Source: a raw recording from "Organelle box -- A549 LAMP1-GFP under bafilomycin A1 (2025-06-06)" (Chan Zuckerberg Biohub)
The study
Live, uninfected A549 human lung adenocarcinoma cells, endogenously GFP-tagged at LAMP1 (a lysosome marker), were given bafilomycin A1 (5 or 50 nM), which blocks lysosomal acidification, or DMSO vehicle, and imaged four times starting about 3 h or 20 h after treatment. Nine fields were filmed per condition.

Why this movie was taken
It is one field of the condition given 5 nM bafilomycin A1 3 h before the first frame; it was not chosen for what it shows. Top left, LAMP1-GFP; top right, brightfield, one plane; bottom left, nuclear stain; bottom right, merge of GFP (green) and nuclear stain (magenta). Four frames, at 3, 4.65, 5.65 and 6.65 h after treatment; there is no frame from before treatment. Spinning-disk confocal, 0.349 µm per pixel. GFP is a maximum projection that may not span the cells' whole depth. Fluorescence is reduced in size and shown with fixed contrast at gamma 0.7, so the brightest parts can saturate. Bleaching, drift and focus are uncorrected, and cells can move, divide or detach unseen between frames. Fields of one well may overlap and are not independent replicates.

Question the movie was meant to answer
Do the brightness, size, number or position of LAMP1-GFP structures, or the cells themselves, change between about 3 and 6.65 h in 5 nM bafilomycin A1, and how do they compare with vehicle, the higher dose and the longer treatment?

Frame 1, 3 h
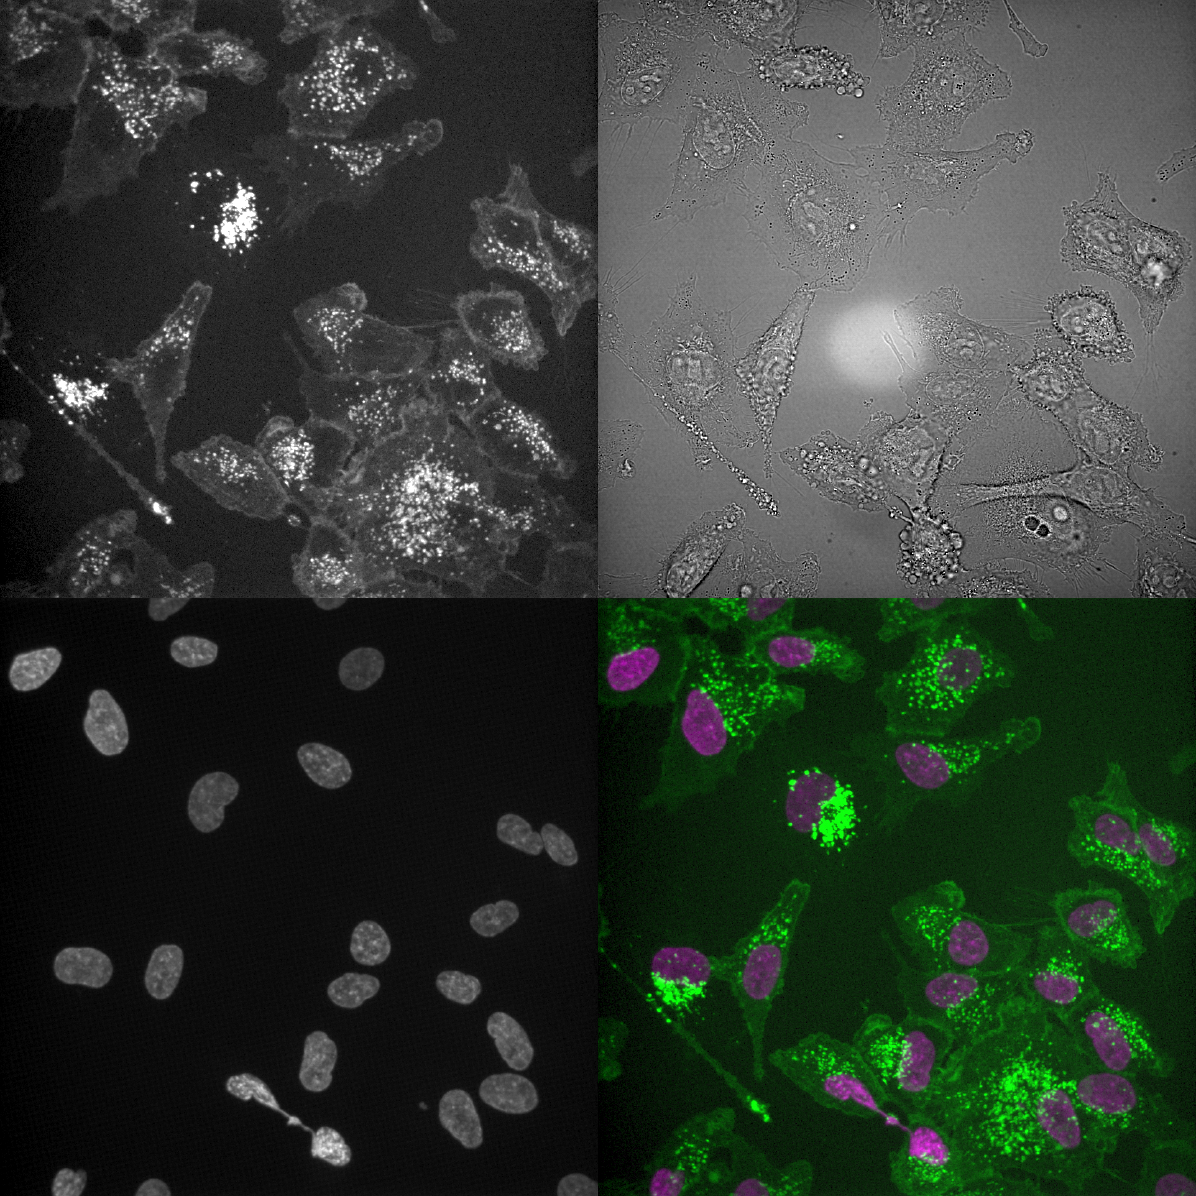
LAMP1 is an abundant glycoprotein of the lysosomal membrane, so LAMP1-GFP marks lysosomes and late endosomes in these A549 cells. The V-ATPase normally pumps protons into these organelles, which activates their hydrolases and lets them digest endocytic and autophagic cargo. Bafilomycin A1 blocks that pump. In neuroblastoma cells, 10 nM for 48 h roughly tripled LAMP1 protein while 1 nM did little (PMC3973706), so 5 nM for a few hours may sit near the threshold of an effect.

At 3 h, most cells are spread and attached, with intact interphase nuclei. Their lysosomes are discrete puncta gathered on one side of the nucleus, probably around the microtubule-organizing centre, with fewer toward the edge. Fainter LAMP1 outlines many cells, consistent with a pool at the plasma membrane. Two cells carry far brighter, tightly clustered puncta with almost no visible surface signal, so cells already differ greatly in LAMP1 amount or distribution. Saturation there hides individual organelles, and one of these two nuclei is already notched beside its cluster. A long, thin process also carries puncta to its tip.

Two bright, coarse chromatin masses in two cell bodies stay joined by a thin DNA strand, a chromatin bridge that suggests a division not yet resolved. Both bodies bleb, and so do the edges of several other cells, so blebbing is not special to the bridge. A very large, flat cell, crossed by an elongated neighbour, holds two vacuoles up to about 5 µm wide and a small extra DNA body, probably a micronucleus. Without an earlier frame, none of these features can be assigned to the drug.

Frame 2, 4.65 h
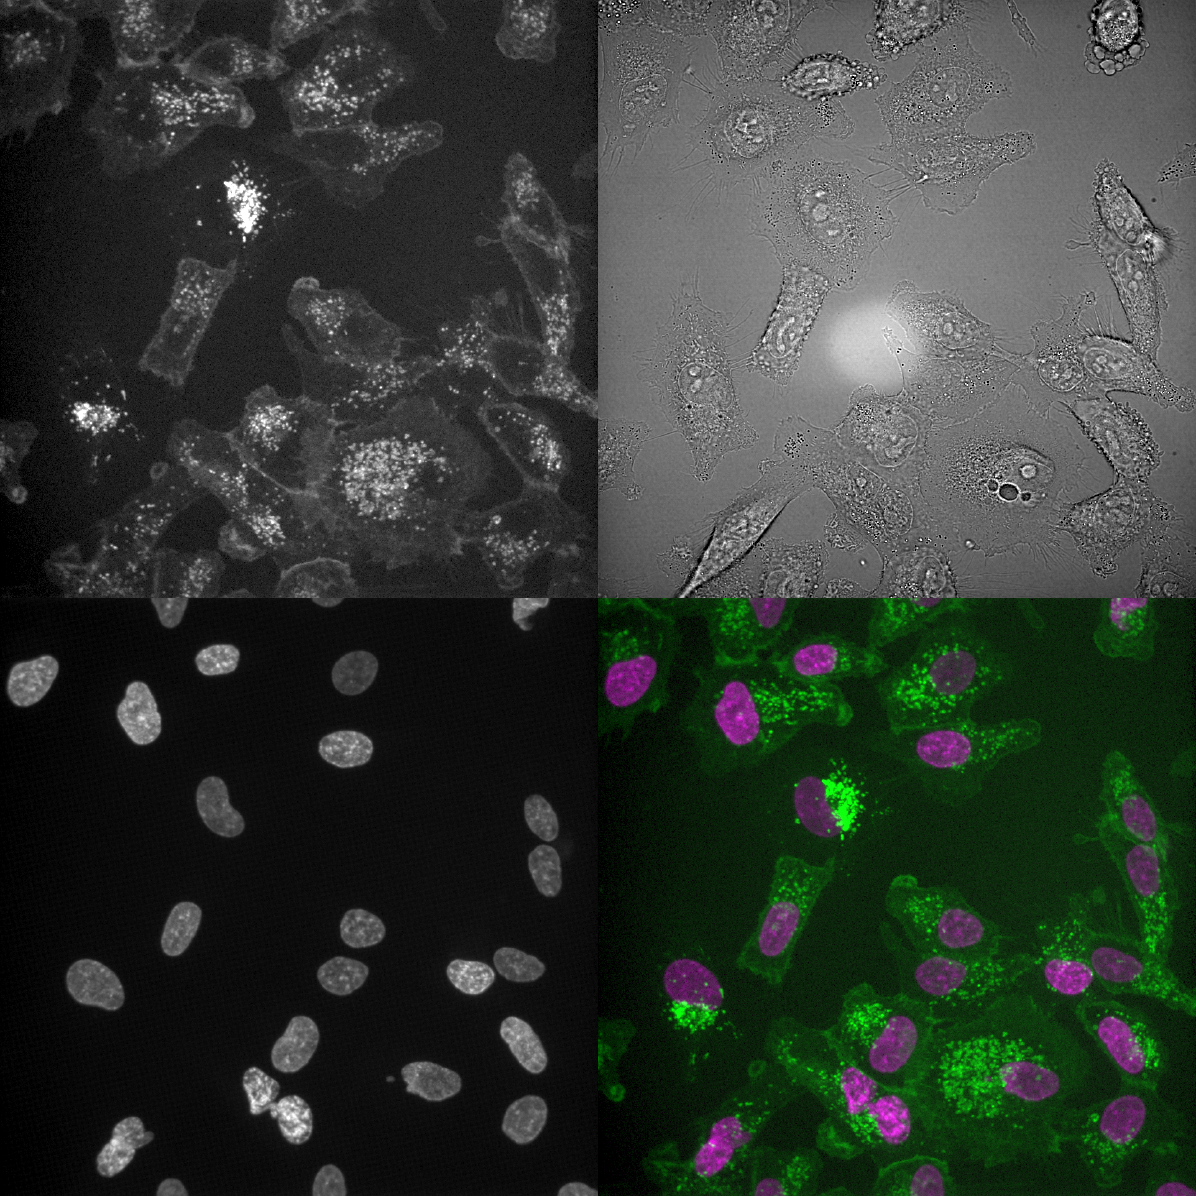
The daughters of the unresolved division draw back together. Their bodies and the DNA strand between them have shortened until the two masses lie side by side as lobed nuclei with a small chromatin knot between, inside what looks like one flattened cytoplasm that has lost its blebs. Their two lysosome clusters are still distinct, but no LAMP1-marked boundary separates them. Regressed cytokinesis would fit, because an unresolved chromatin bridge can end in furrow regression and a tetraploid cell (PMC8699595); without a membrane marker, two closely apposed cells remain possible.

Elsewhere the cells stay motile and keep their lysosomes near the nucleus, with no clear swelling or dispersal. The spindle-shaped cell has drawn in its tail and become blocky, the long punctate process has gone, probably by retraction, and the elongated cell has moved off the large cell, whose puncta now look more even and separate. Puncta signal across the field is about two-thirds of its earlier value, and cell outlines fade less. Vehicle fields lose about as much over the same interval, so the fall is probably bleaching rather than loss of LAMP1 to bafilomycin. The two brightest cells remain outliers.

The large cell's biggest vacuole is now about 7 µm wide and indents its nucleus. Another rounded cell with large blebs now lies at the field's edge.

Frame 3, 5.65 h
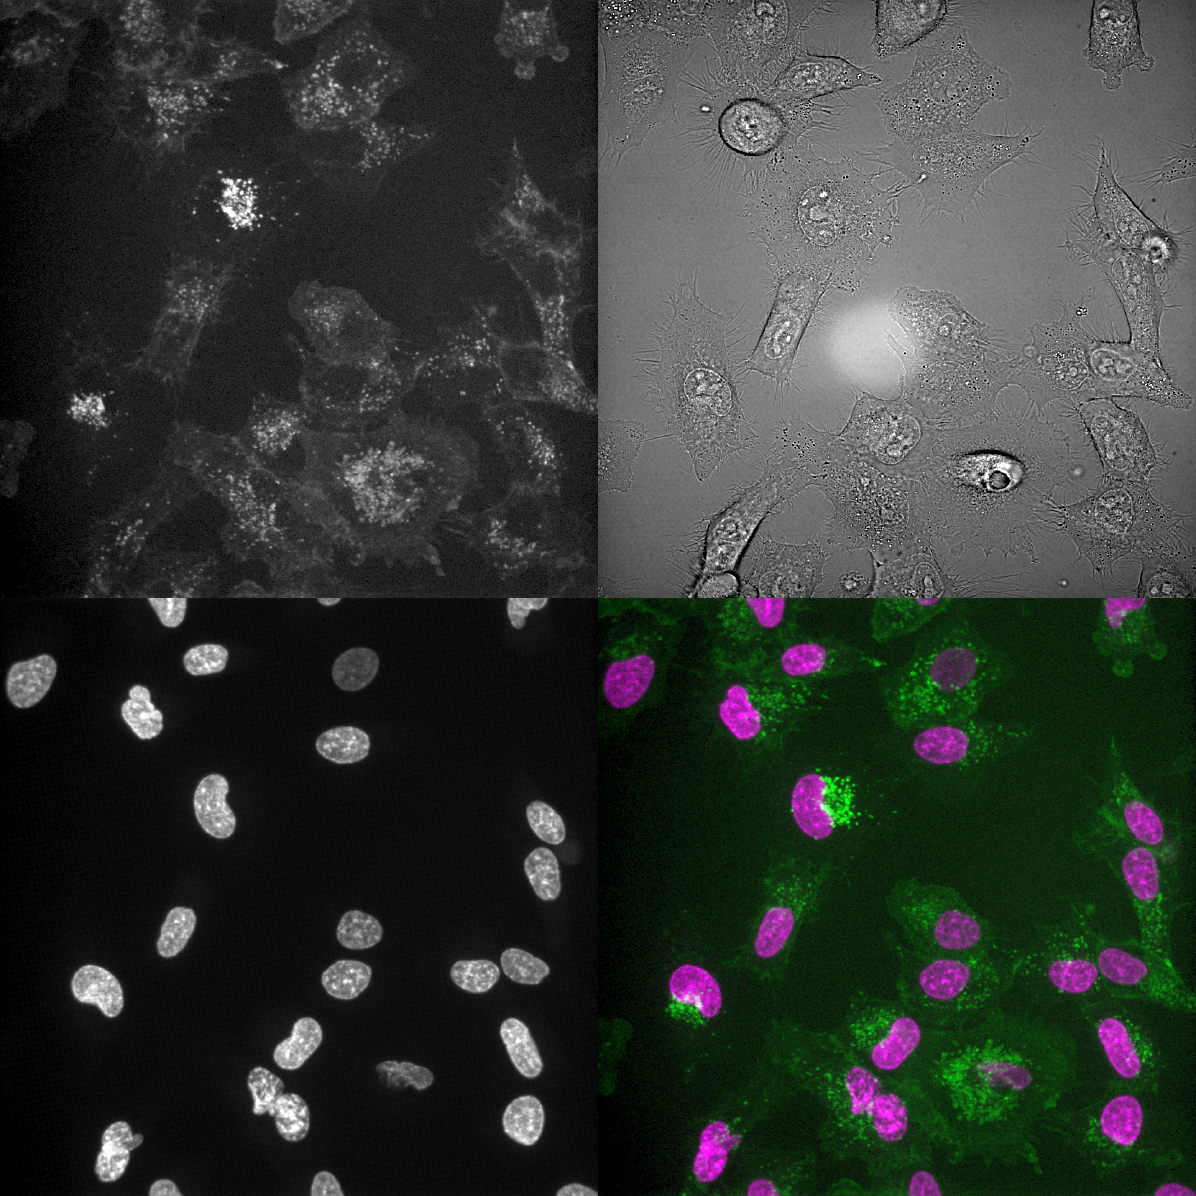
The two nuclei from the bridged pair now sit within one spread cytoplasm, and their lysosomes, two clusters an hour ago, form one continuous band along both nuclei. Sharing a lysosome array strengthens the case that cytokinesis regressed into one binucleate cell, though no membrane label proves it.

LAMP1-GFP falls across the field while lysosomes stay beside the nucleus, without clear swelling or dispersal. Even the two brightest cells dim enough for separate puncta to emerge, and cell outlines fade too, which argues against LAMP1 simply moving to the surface. Vehicle fields dim to the same extent, so bleaching is the likeliest cause. Nuclear stain about doubles at the median; it does so in vehicle as well, probably by continued dye uptake, so it does not mean more DNA.

One bright cell's nucleus is newly indented beside its lysosomes, to about 1.5 µm; the other was already notched and has barely changed. An ordinary cell's bean-shaped nucleus deepens as much beside its own cluster, so extreme LAMP1 brightness is not required. The centrosome and cytoskeleton may press on the envelope there. Near the top, one cell body has rounded to about 24 µm, leaving radiating retraction fibres; its lobed, uncondensed nucleus argues against metaphase. The blebbing cell at the edge has partly smoothed and elongated.

The large cell stays spread, but its nucleus looks smaller, dim and crumpled beside one prominent vacuole. Its total stain falls by over a third while most others rise, so part of it has probably lifted out of the imaged depth as the vacuole deforms it.

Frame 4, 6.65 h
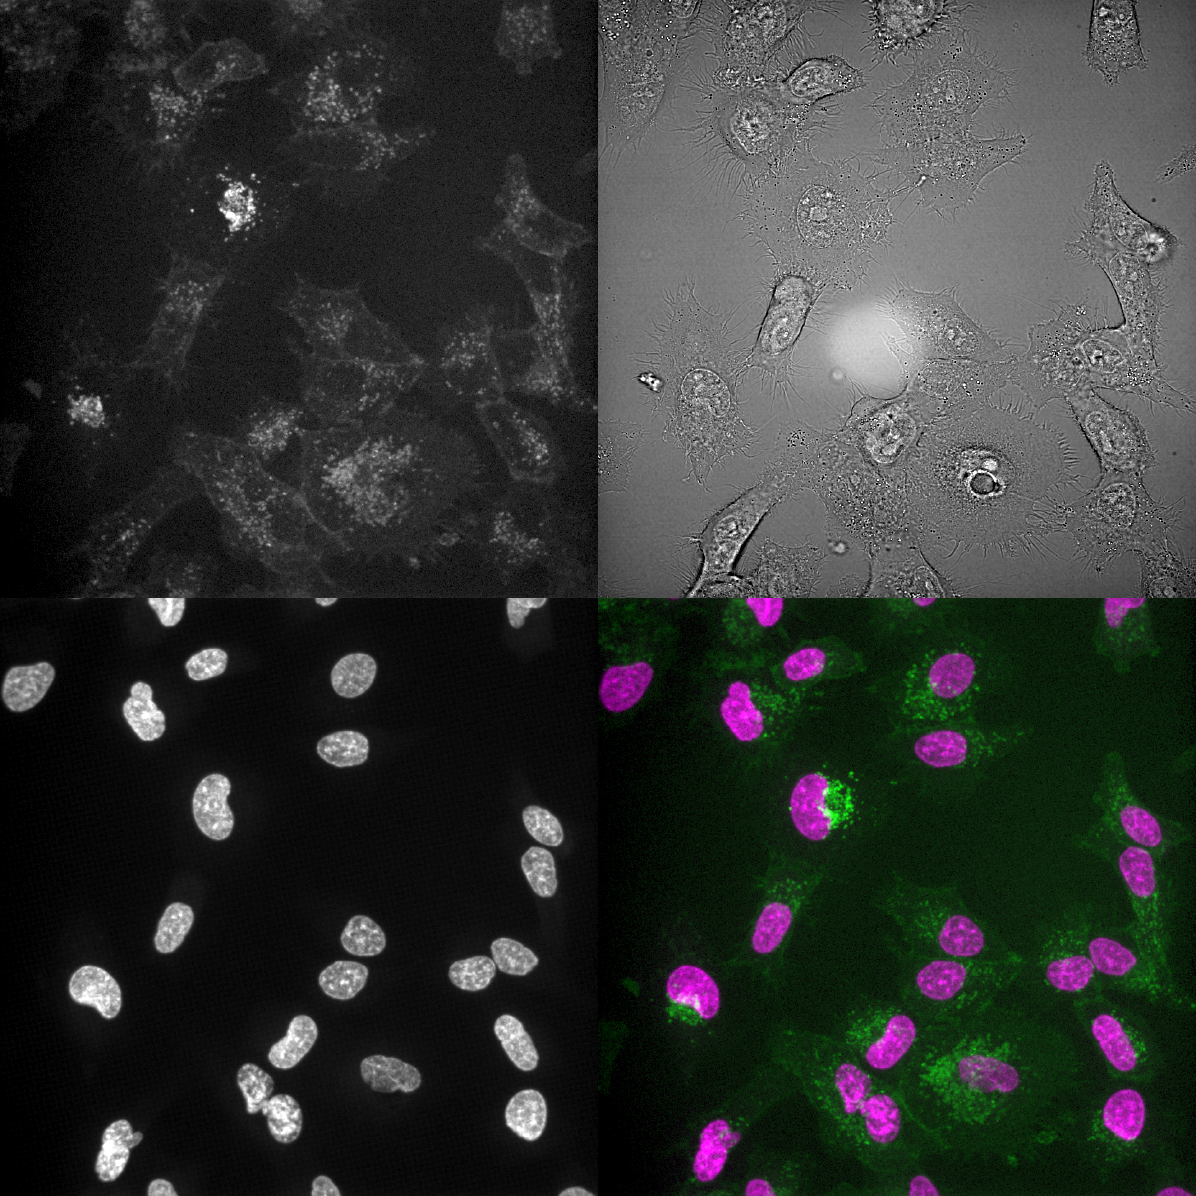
The cells recover their shape rather than progressing toward death. The large cell's nucleus regains most of its area, with a residual notch and fine lines that may be folds, beside a vacuole that has grown to about 9 µm. Its total stain doubles in an hour, far more than in most neighbours. That is too fast for DNA replication, so reversible deformation by the vacuole, with part of the nucleus previously outside the imaged depth, fits best. The rounded cell near the top has respread with its lobed nucleus unchanged, so it rounded transiently without visibly dividing, probably through actomyosin contraction and readhesion. The blebbing cell has largely smoothed out. The paired nuclei remain together around their shared lysosome band, so the probable failed division has persisted through two more frames.

Lysosomes remain small and perinuclear. Puncta lose roughly another third of their signal, a fraction like that of each earlier step even though the first gap was longer; that favours bleaching at each exposure over a steady biological loss. One of the two brightest clusters looks more compact; fusion, tighter packing and bleaching of its saturated core cannot be separated. LAMP1 outlines look sharper in a few cells that have narrowed, probably because their edges thickened, rather than showing a field-wide shift to the surface.

Over 3–6.65 h, puncta signal falls to about a quarter without obvious swelling or dispersal. Vehicle fields fall just as far, so this dimming gives no evidence of a response to 5 nM bafilomycin.

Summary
LAMP1 sits in the membranes of lysosomes and late endosomes, which the V-ATPase normally acidifies so their hydrolases can digest cargo. Bafilomycin A1 blocks that pump, but LAMP1-GFP shows where lysosomes are and how much LAMP1 they carry, not their pH.

At 3 h, most A549 cells hold small lysosomes beside the nucleus, two hold far brighter clusters, and two cell bodies are joined by a chromatin bridge. By 4.65 h, puncta have dimmed, a long punctate process has gone, and the bridged masses lie side by side. At 5.65 h, those two nuclei share one lysosome band, LAMP1-GFP has fallen further while nuclear stain has about doubled, one cell has rounded on retraction fibres, and the large vacuolated cell's nucleus looks crumpled. By 6.65 h, the rounded cell has respread and that nucleus is broad again, though notched. Lysosomes remain perinuclear, and no cell visibly dies or completes a division, although unseen events between frames remain possible.

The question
Neither lysosomes nor cells show a change here that can be credited to 5 nM bafilomycin. Puncta signal falls at every step, to about 25% by 6.65 h, but two vehicle fields fall to 23–27% and a second 5 nM field to 21%. The fraction lost per frame is similar despite unequal gaps, which points to bleaching. Detected puncta fall by about a quarter in both conditions as they sink toward background, so true number is unresolved. Apparent spot width stays near 1.3 µm, as in vehicle, which excludes gross swelling but not changes below this resolution. Position stays perinuclear. Nuclear stain rises 2.2–2.5-fold in vehicle and 2.7-fold here, so that is not a clear drug effect either.

One field at 50 nM differs: puncta signal falls to about 6%, and by 6.65 h many cells have rounded up. One field at 20 h in 5 nM starts with fainter puncta and relatively strong, diffuse LAMP1 across the cell, but no 20 h vehicle was compared. Both need replicate wells, and without a pre-treatment frame an earlier response to 5 nM could have been missed.

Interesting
1. The bridged pair probably regressed into one binucleate cell: the DNA strand shortens by 4.65 h, and two lysosome clusters become one band along both nuclei by 5.65 h. Unresolved bridges are known to end this way (PMC8699595). The approach of the nuclei is clear, the shared cytoplasm likely, and any drug link unknown. A membrane marker, tubulin and frames every few minutes, with vehicle, would test it.

2. Nuclei become notched where lysosomes cluster. One very bright cell is notched from 3 h, the other only by 5.65 h, when an ordinary cell's nucleus also deepens to about 1.5 µm. Centrosomal crowding or cytoskeletal force may deform the envelope; the cause is a guess. Imaging tubulin, actin and lamin, with and without nocodazole, would test it. The two bright cells also show almost no surface LAMP1; autofluorescent lysosomal contents could contribute, which untagged cells would show.

3. The large cell's biggest vacuole widens from about 5 to 9 µm as the nucleus beside it deforms and then recovers. Fusion and swelling are both plausible, but focus could contribute and no clear LAMP1 rim identifies it. Vacuolated cells also appear in a vehicle field by 6.65 h, so vacuoles alone do not indicate bafilomycin. Z-stacks with dextran, lipid and endosome markers would help.

4. Bleb-covered edges at 3 h largely give way to smoother cells with spiky fringes by 5.65–6.65 h. Vehicle fields also contain blebbing cells and develop the same fringes, so the shift more likely reflects handling, adhesion or light than bafilomycin. Actin and adhesion markers in unilluminated fields would separate these.

